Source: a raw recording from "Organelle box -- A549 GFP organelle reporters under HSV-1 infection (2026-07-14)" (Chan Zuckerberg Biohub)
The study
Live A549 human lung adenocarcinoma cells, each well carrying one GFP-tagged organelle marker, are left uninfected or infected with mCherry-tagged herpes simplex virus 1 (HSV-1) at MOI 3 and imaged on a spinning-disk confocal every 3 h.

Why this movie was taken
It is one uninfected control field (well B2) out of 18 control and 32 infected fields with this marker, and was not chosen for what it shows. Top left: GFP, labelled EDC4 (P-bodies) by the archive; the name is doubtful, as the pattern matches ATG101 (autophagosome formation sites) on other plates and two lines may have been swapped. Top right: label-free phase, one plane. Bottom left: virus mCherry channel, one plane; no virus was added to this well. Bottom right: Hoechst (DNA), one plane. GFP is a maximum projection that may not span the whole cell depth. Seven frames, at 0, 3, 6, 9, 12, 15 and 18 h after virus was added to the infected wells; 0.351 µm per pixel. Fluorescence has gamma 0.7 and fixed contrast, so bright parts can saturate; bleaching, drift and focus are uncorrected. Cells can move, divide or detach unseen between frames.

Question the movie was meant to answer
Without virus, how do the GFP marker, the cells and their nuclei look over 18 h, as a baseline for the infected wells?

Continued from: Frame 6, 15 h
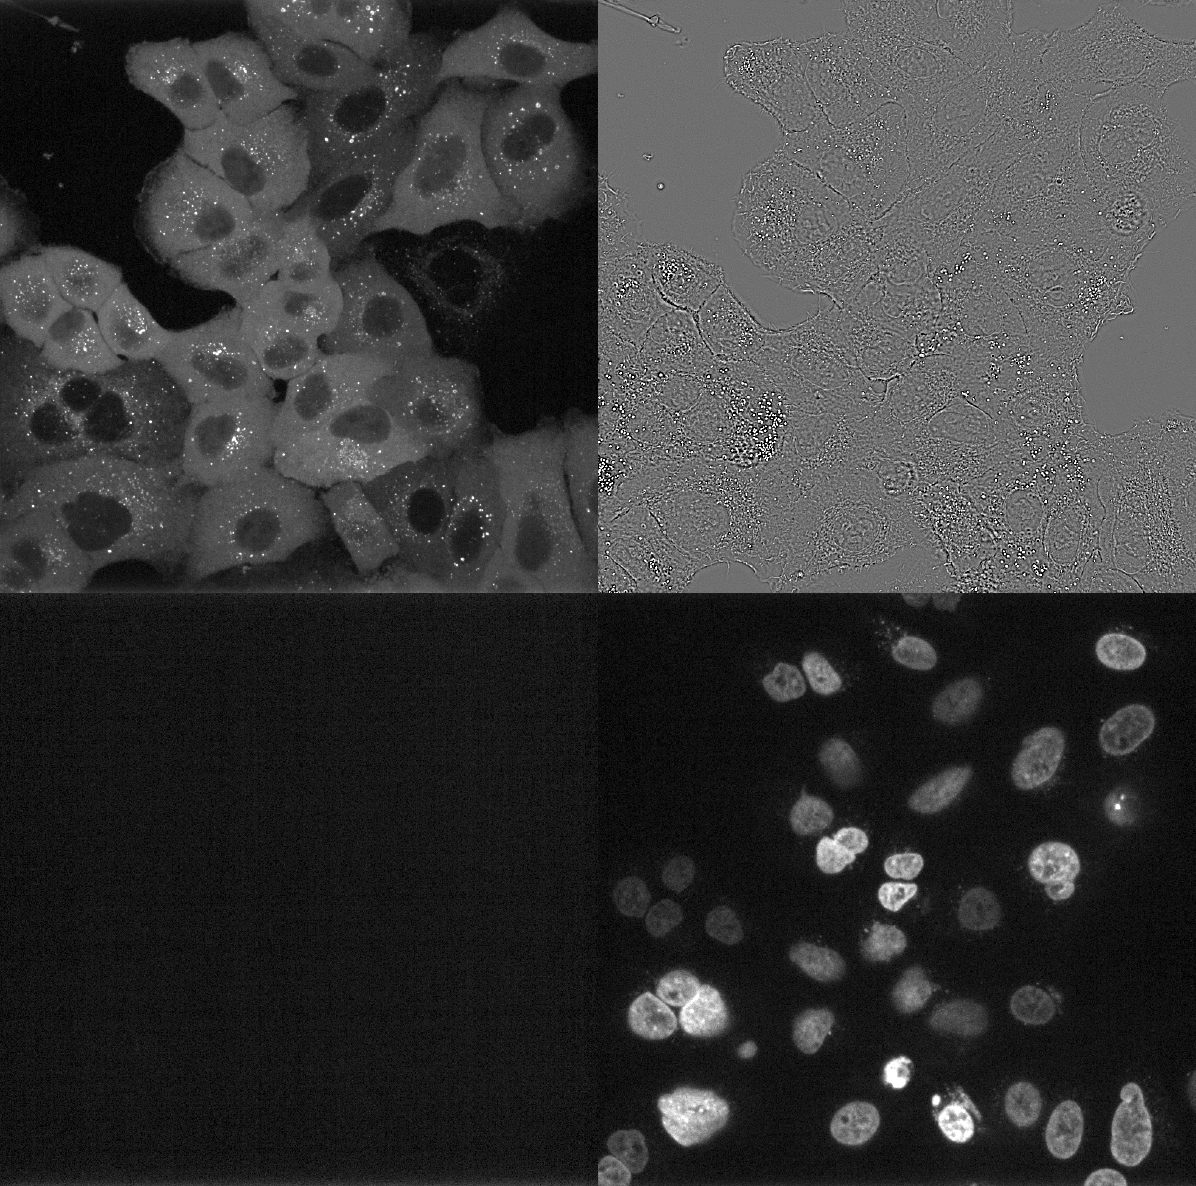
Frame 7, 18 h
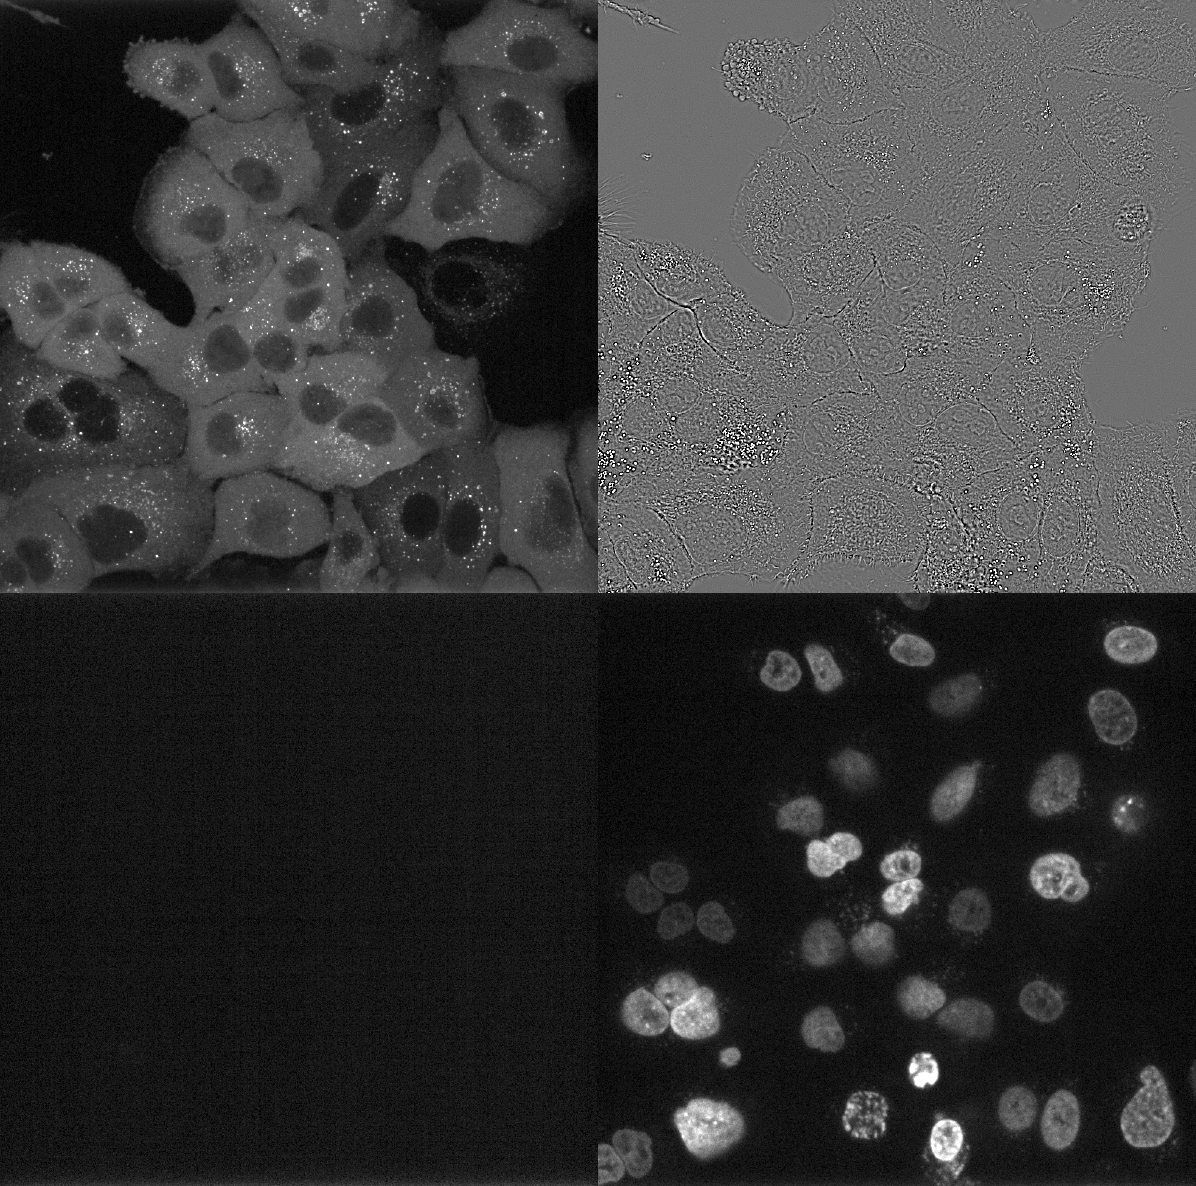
A cell at the lower edge of the group is entering mitosis: its nucleus, smooth-edged with nucleoli at 15 h, now holds separate condensed chromatin clumps in a round outline, and its nucleoli have disappeared in phase, fitting late prophase or prometaphase. GFP in the nuclear area has risen from about 0.6 to 0.8 of the cytoplasmic level, probably as the envelope becomes leaky. Its puncta are still there, about as many as at 15 h and ringing the old nuclear area, but dimmer, with roughly a third fewer bright ones. The cell is still fairly spread, so this hints that loss is only beginning as the envelope opens; it does not show that puncta dissolve at mitotic entry.

The former metaphase cell's daughters have larger, rounder, more textured nuclei and broader, puncta-rich cytoplasm, as expected of continued G1 re-spreading. At the upper tip, one cell, a daughter from a division before 12 h, has blebbed along its free edge; its uncondensed nucleus fits cortical contraction or retraction. Two of three cells that blebbed at 0 h flattened again, so this need not mean death, though early stress is possible. The small ragged cell has narrowed again, so its health remains uncertain. The remnants of dead cells are still in place.

mCherry remains at background. Over 18 h, cells spread from about 54% to 81% of the field. The uninfected baseline is migration, division, limited death and persistent interphase puncta whose density falls as cells flatten.

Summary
These uninfected A549 cells maintain their tagged protein as a diffuse cytoplasmic pool, largely excluded from interphase nuclei, plus puncta that often gather beside the nucleus. From 0 to 9 h, they spread and migrated without a common direction, opening and closing gaps; over 18 h their cover rose from about 54% to 81% of the field. Two small cells with compact nuclei at 0 h were probably new daughters, re-expanded by 3 h. Three other cells were blebbing at 0 h: two flattened by 3 to 6 h, and one was lost and probably became a granular corpse. Division was plainest at 12 h, when one cell was in metaphase, another in anaphase, and three pairs had replaced single cells. Both mitotic cells had few puncta. By 15 h their daughters had puncta and GFP-excluded nuclei again, and they were re-spreading to close the gaps. At 18 h another cell was in late prophase or prometaphase and still held its puncta, somewhat dimmed. The nuclei in view rose from roughly 30 to nearly 40, through division and probably some migration. Death was limited, but its remnants, at least three DNA bodies in granular masses, stayed for hours. A trinucleate cell persisted to 18 h.

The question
The movie answers the question partly. It shows clearly that, without virus, most cells stay attached, migrate and divide, with intact but variable nuclei, including multinucleate and lobed forms. Puncta persist in interphase: roughly 900 to 1,000 are detectable in every frame, but because the cells spread, their density falls from about 38 to 26 per 1000 µm² of cell, mostly between 3 and 6 h. Two other uninfected fields fall from 41 to 43 down to about 23. Focus, bleaching and crowded puncta limit these counts. mCherry in the cells stays at background throughout, whereas an infected field rises clearly by 9 h. The infected-well comparison should therefore be time-matched, and allow for puncta loss in mitosis (12 h) and their return (15 h), large cell-to-cell differences, reversible blebbing, and some death. One field at 3 h intervals cannot give reliable rates, or tell whether the marker is EDC4 or ATG101.

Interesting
1. Puncta may dissolve in mitosis and re-form in G1, perhaps through mitotic phosphorylation. Two cells agree, with losses of about three quarters, but both had contracted. The 18 h cell keeps its puncta while chromatin is condensed and GFP is entering the nucleus, so loss probably comes around or after envelope breakdown. P-bodies mostly vanish during or minutes before breakdown, occasionally after (PMC3534667), and early autophagy sites are repressed at mitotic onset (PMC7138195), so this does not identify the marker. My confidence is modest. Full-depth imaging every few minutes, with CDK1 inhibition and co-staining for DDX6 and FIP200, would test this.

2. The low-GFP cell shows fine perinuclear granules and a faint perinuclear haze, much dimmer than its neighbours' puncta, from 0 to 18 h, beside a nucleus with a small companion body that also excludes GFP. The granules could be autofluorescent lysosomes in a non-expressing cell, or marker on organelles. I am unsure. Unlabelled parental cells, spectral imaging and LAMP1 staining would separate these; lamin staining would show whether the companion is a micronucleus or a lobe.

3. Fine Hoechst specks lie in the cytoplasm beside many nuclei (0, 9 and 18 h), and also in the two other uninfected fields examined, one from another well. They could be dye in lysosomes, mitochondrial DNA, ingested debris or mycoplasma. The specks are clear, but their cause is not. LysoTracker, TFAM staining and mycoplasma PCR would distinguish these, which matters because contamination could alter infection responses.

